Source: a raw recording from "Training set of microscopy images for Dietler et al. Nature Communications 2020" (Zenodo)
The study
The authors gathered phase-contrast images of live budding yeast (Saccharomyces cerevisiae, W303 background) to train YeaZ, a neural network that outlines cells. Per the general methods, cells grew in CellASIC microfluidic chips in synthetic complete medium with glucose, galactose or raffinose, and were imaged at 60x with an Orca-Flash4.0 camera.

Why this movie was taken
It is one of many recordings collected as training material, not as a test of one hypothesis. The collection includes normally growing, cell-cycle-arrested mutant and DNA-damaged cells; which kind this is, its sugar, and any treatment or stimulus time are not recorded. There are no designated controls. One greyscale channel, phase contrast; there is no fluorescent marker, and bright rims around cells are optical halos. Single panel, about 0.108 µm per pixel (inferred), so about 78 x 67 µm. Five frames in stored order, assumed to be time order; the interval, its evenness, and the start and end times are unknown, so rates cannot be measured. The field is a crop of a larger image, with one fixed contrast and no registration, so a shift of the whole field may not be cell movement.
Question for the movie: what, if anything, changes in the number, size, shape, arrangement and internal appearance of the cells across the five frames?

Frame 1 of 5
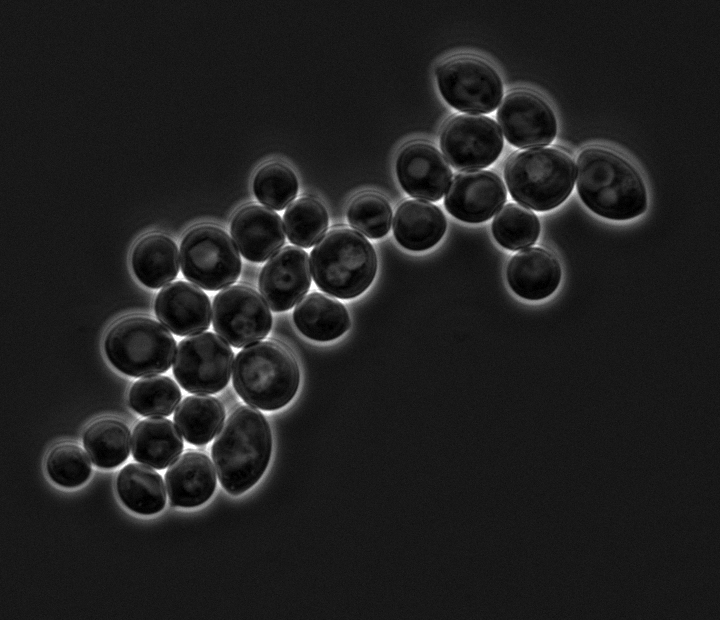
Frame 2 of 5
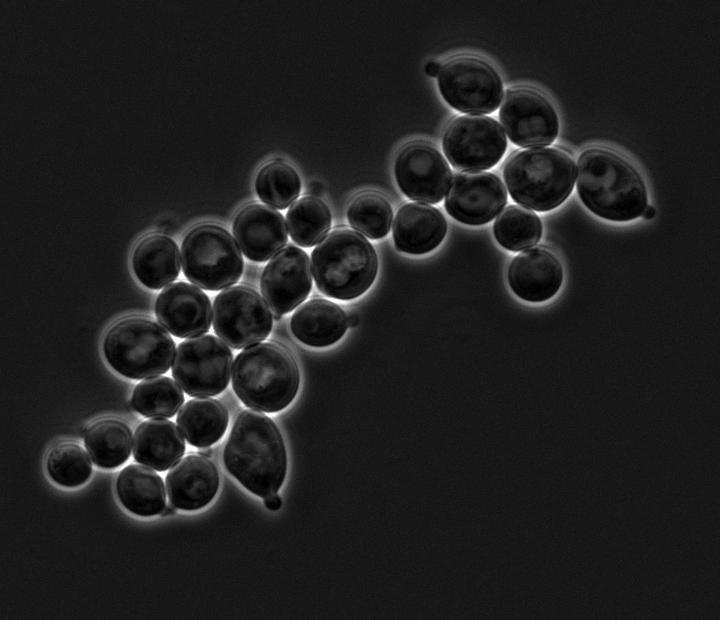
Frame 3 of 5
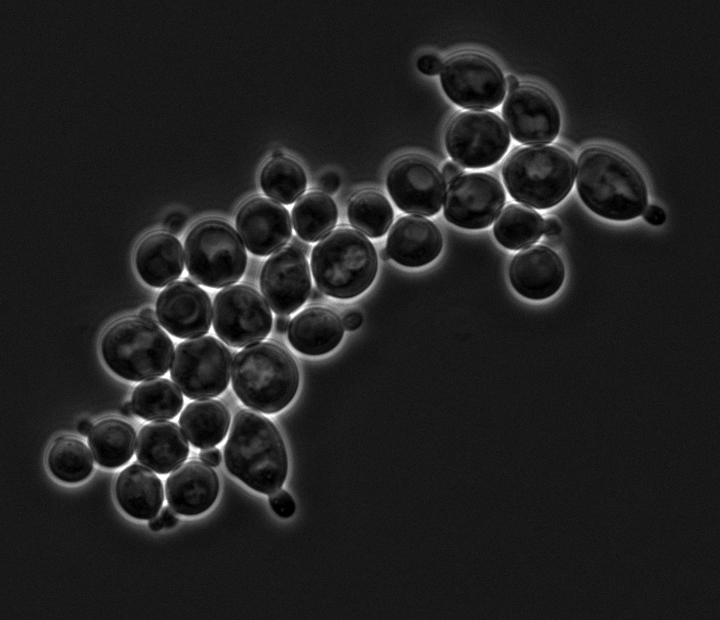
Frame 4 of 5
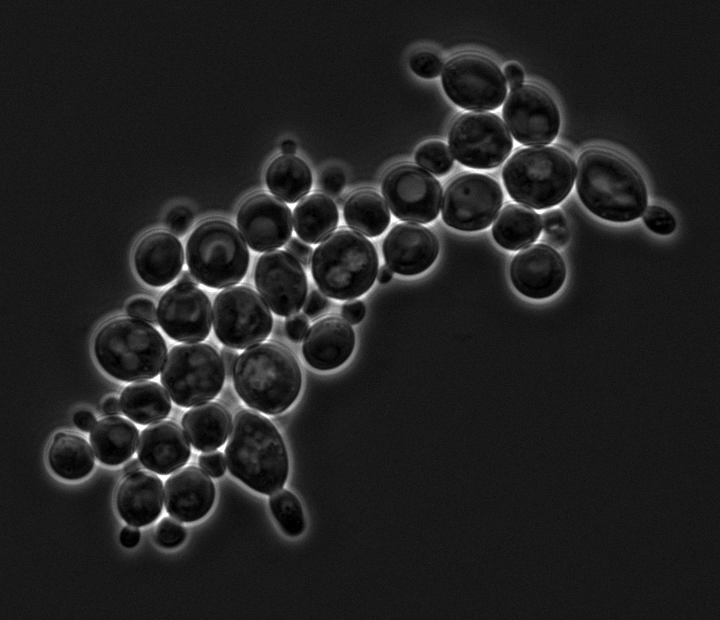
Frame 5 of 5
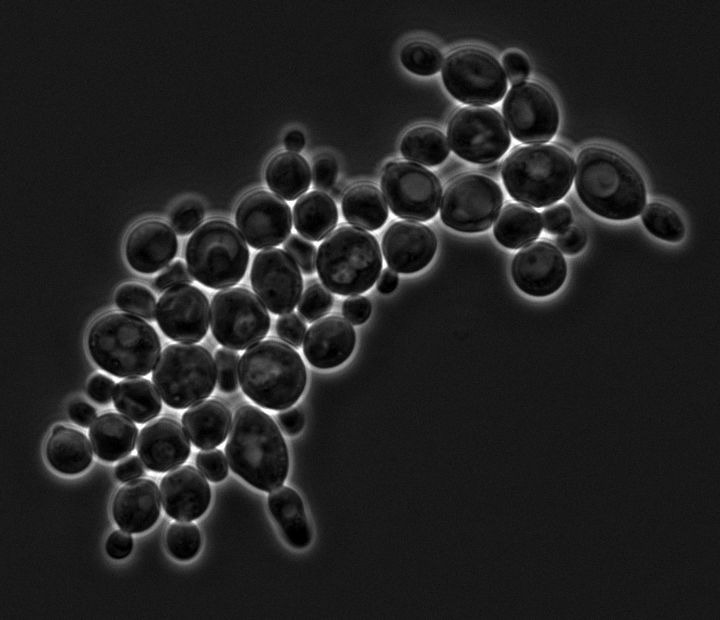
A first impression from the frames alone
Neighbouring cells bud side by side at about the same time, suggesting axial budding by mother-daughter pairs. Buds repeatedly appear as close pairs next to the junction of two touching cells, most clearly in frame 3 at the end of the larger clump. In haploid yeast, mother and daughter both bud beside their last shared division site, so paired buds would fit axial budding by former partners. Normal daughters usually bud later than mothers, so similar timing within pairs would also support release from a shared block. Ancestry is not visible, and free gaps at junctions could give the same pattern.

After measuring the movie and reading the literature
Paired neighbouring buds are no commoner than chance
Two neighbouring yeast cells do bud side by side, but only 1 such close pair was found among 43 early buds in two image crops, where random placement predicts about 2 to 3, so the pictures do not show that paired budding follows family ties.

Lineage, ploidy and scars, which would decide whether paired buds come from mother-daughter axial budding, cannot be read from this file. What can be tested is whether close pairs exceed chance, and they do not: 1 among 43 frame-3 buds, where 2.24-3.41 are expected.

What is seen. The main movie begins with 32 cells and no clearly visible bud; 27 of 32 have budded by frame 5, most in frames 2-4. One of the reader's three pairs is plain: two touching mothers at the end of the larger clump carry buds 1.35 um apart in frame 3. The second pair sits together, but its second bud is clear only in frames 4-5. The third could not be confirmed; the likeliest buds are 6.28 um apart.

Is pairing special? Buds were rotated at random around their own mothers, avoiding other mothers. The count is 1 versus 1.27 expected with only sure mothers, and 3 versus 4.99 at 3.0 um. There is no significant deficit either (p=0.33). Planting three ideal pairs per crop would be detected 95% of the time, one pair only 18%. Frequent axial pairing is therefore disfavoured; one or two true pairs per crop are not excluded. Earlier tests that missed the visible pair were dropped, although one gave a marginal excess in the main movie.

Is timing special? Touching cells are no more alike than shuffled ones in the main movie (p=0.56); crop_1 leans that way without reaching significance (p=0.10). A shared wave makes similar timing ordinary.

Bud direction is mixed. Among single-contact cells, 4 of 8 or 3 of 7 bud nearly opposite the contact, while 2 bud 60-74 degrees from it in either set. In the isolated crop_2 pair one cell buds near the junction and one opposite. This would fit bipolar budding or a faded axial mark, but neighbours are not proven partners.

Could the imaging create it? Flat projection can bring buds at different heights together, and in crop_1 a turning cell created a late pair. Drift, saturation and repeated frames do not explain the pairs.

Release from a pre-Start block is inferred from the wave, large cells and the paper's list of arrested strains; no treatment is recorded. The source text I read does not treat bud sites. The nearest opened paper, PMC3764181, already defines both site patterns, and nothing here adds to it. The claim covers only these two crops, probably one field.

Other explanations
(a) Axial budding by mother-daughter pairs as the general cause of pairing: about 10%. For: 18/29, and loosely 21/19 (at most 2 of the reader's 3 pairs). Against: no excess; three or more ideal pairs per crop would have been detected. A few true axial pairs are not excluded.
(b) Bipolar budding (for example a diploid) as the site rule: about 30%, compatible with chance pairing. For: main cells 1, 7, 14 and crop_1 cells 9, 14 bud at a pole; in the 1 isolated crop_2 pair the smaller cell buds distally, as described for diploid daughters. Against: mixed angles; ploidy and scars unseen.
(c) Haploid cells whose transient axial mark faded during a block: about 25% as the site rule. For: the landmark is transient; size and synchrony suggest a block. Against: block, its length and ploidy are unrecorded.
(d) Late rotation creating apparent pairs: seen in 1 case, crop_1 cells 21 and 8; does not explain 18/29.
(e) Flat projection bringing together buds at different heights: could affect 21/19, partly out of focus; unlikely to create all of 18/29, where both necks are visible in frame 4.

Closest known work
Nearest opened: PMC3764181. It describes axial budding from a transient haploid mark, bipolar budding in diploids with first bud distal, and bipolar marks that persist through starvation. Same: the site categories. Differs: scar staining and known ploidy. Nothing in the present finding is left as new.
PMC5697893 (opened): states that haploid mother and daughter both bud next to their division site; simulation only.
PMC10617600 (opened): axial landmark is transient; no arrest-release pair count in passages read.
PMC13721752 (opened): G1-cyclin control gives arrest and synchronous release; no bud-site analysis in passages read.
PMC3050797 (not opened; abstract): Bud3 and axial budding.
Chant and Pringle 1995 on loss of axial bias is remembered, not found: a lead only.

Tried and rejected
Neck positions projected on frame-1 ellipses and frame-3 contours both missed the visible pair 18/29 (3.21 and 3.07 um), and some contours in a check collapsed. Their pairing p-values are not used. For completeness, a check gave one result in favour of pairing: main movie, sure mothers, 4 observed under 4.0 um versus 1.49-2.19 expected, p=0.03-0.15 depending on the free-outline rule; the matching crop_1 test gave p=0.30-0.43. The a check median area (21.0 um2) is also dropped for the collapsed contours. Raw bud centres replaced these tests and recover the pair at 1.35 um. Remaining limits: circular mothers, one annotator, uneven visibility of buds in gaps, five frames, unknown interval, and one flat image plane. The emergence-frame and angle results of a check come from the same annotations; angles use rough contours and were rechecked in a check with raw centres. Four literature searches for loss of axial budding after arrest found no direct test.

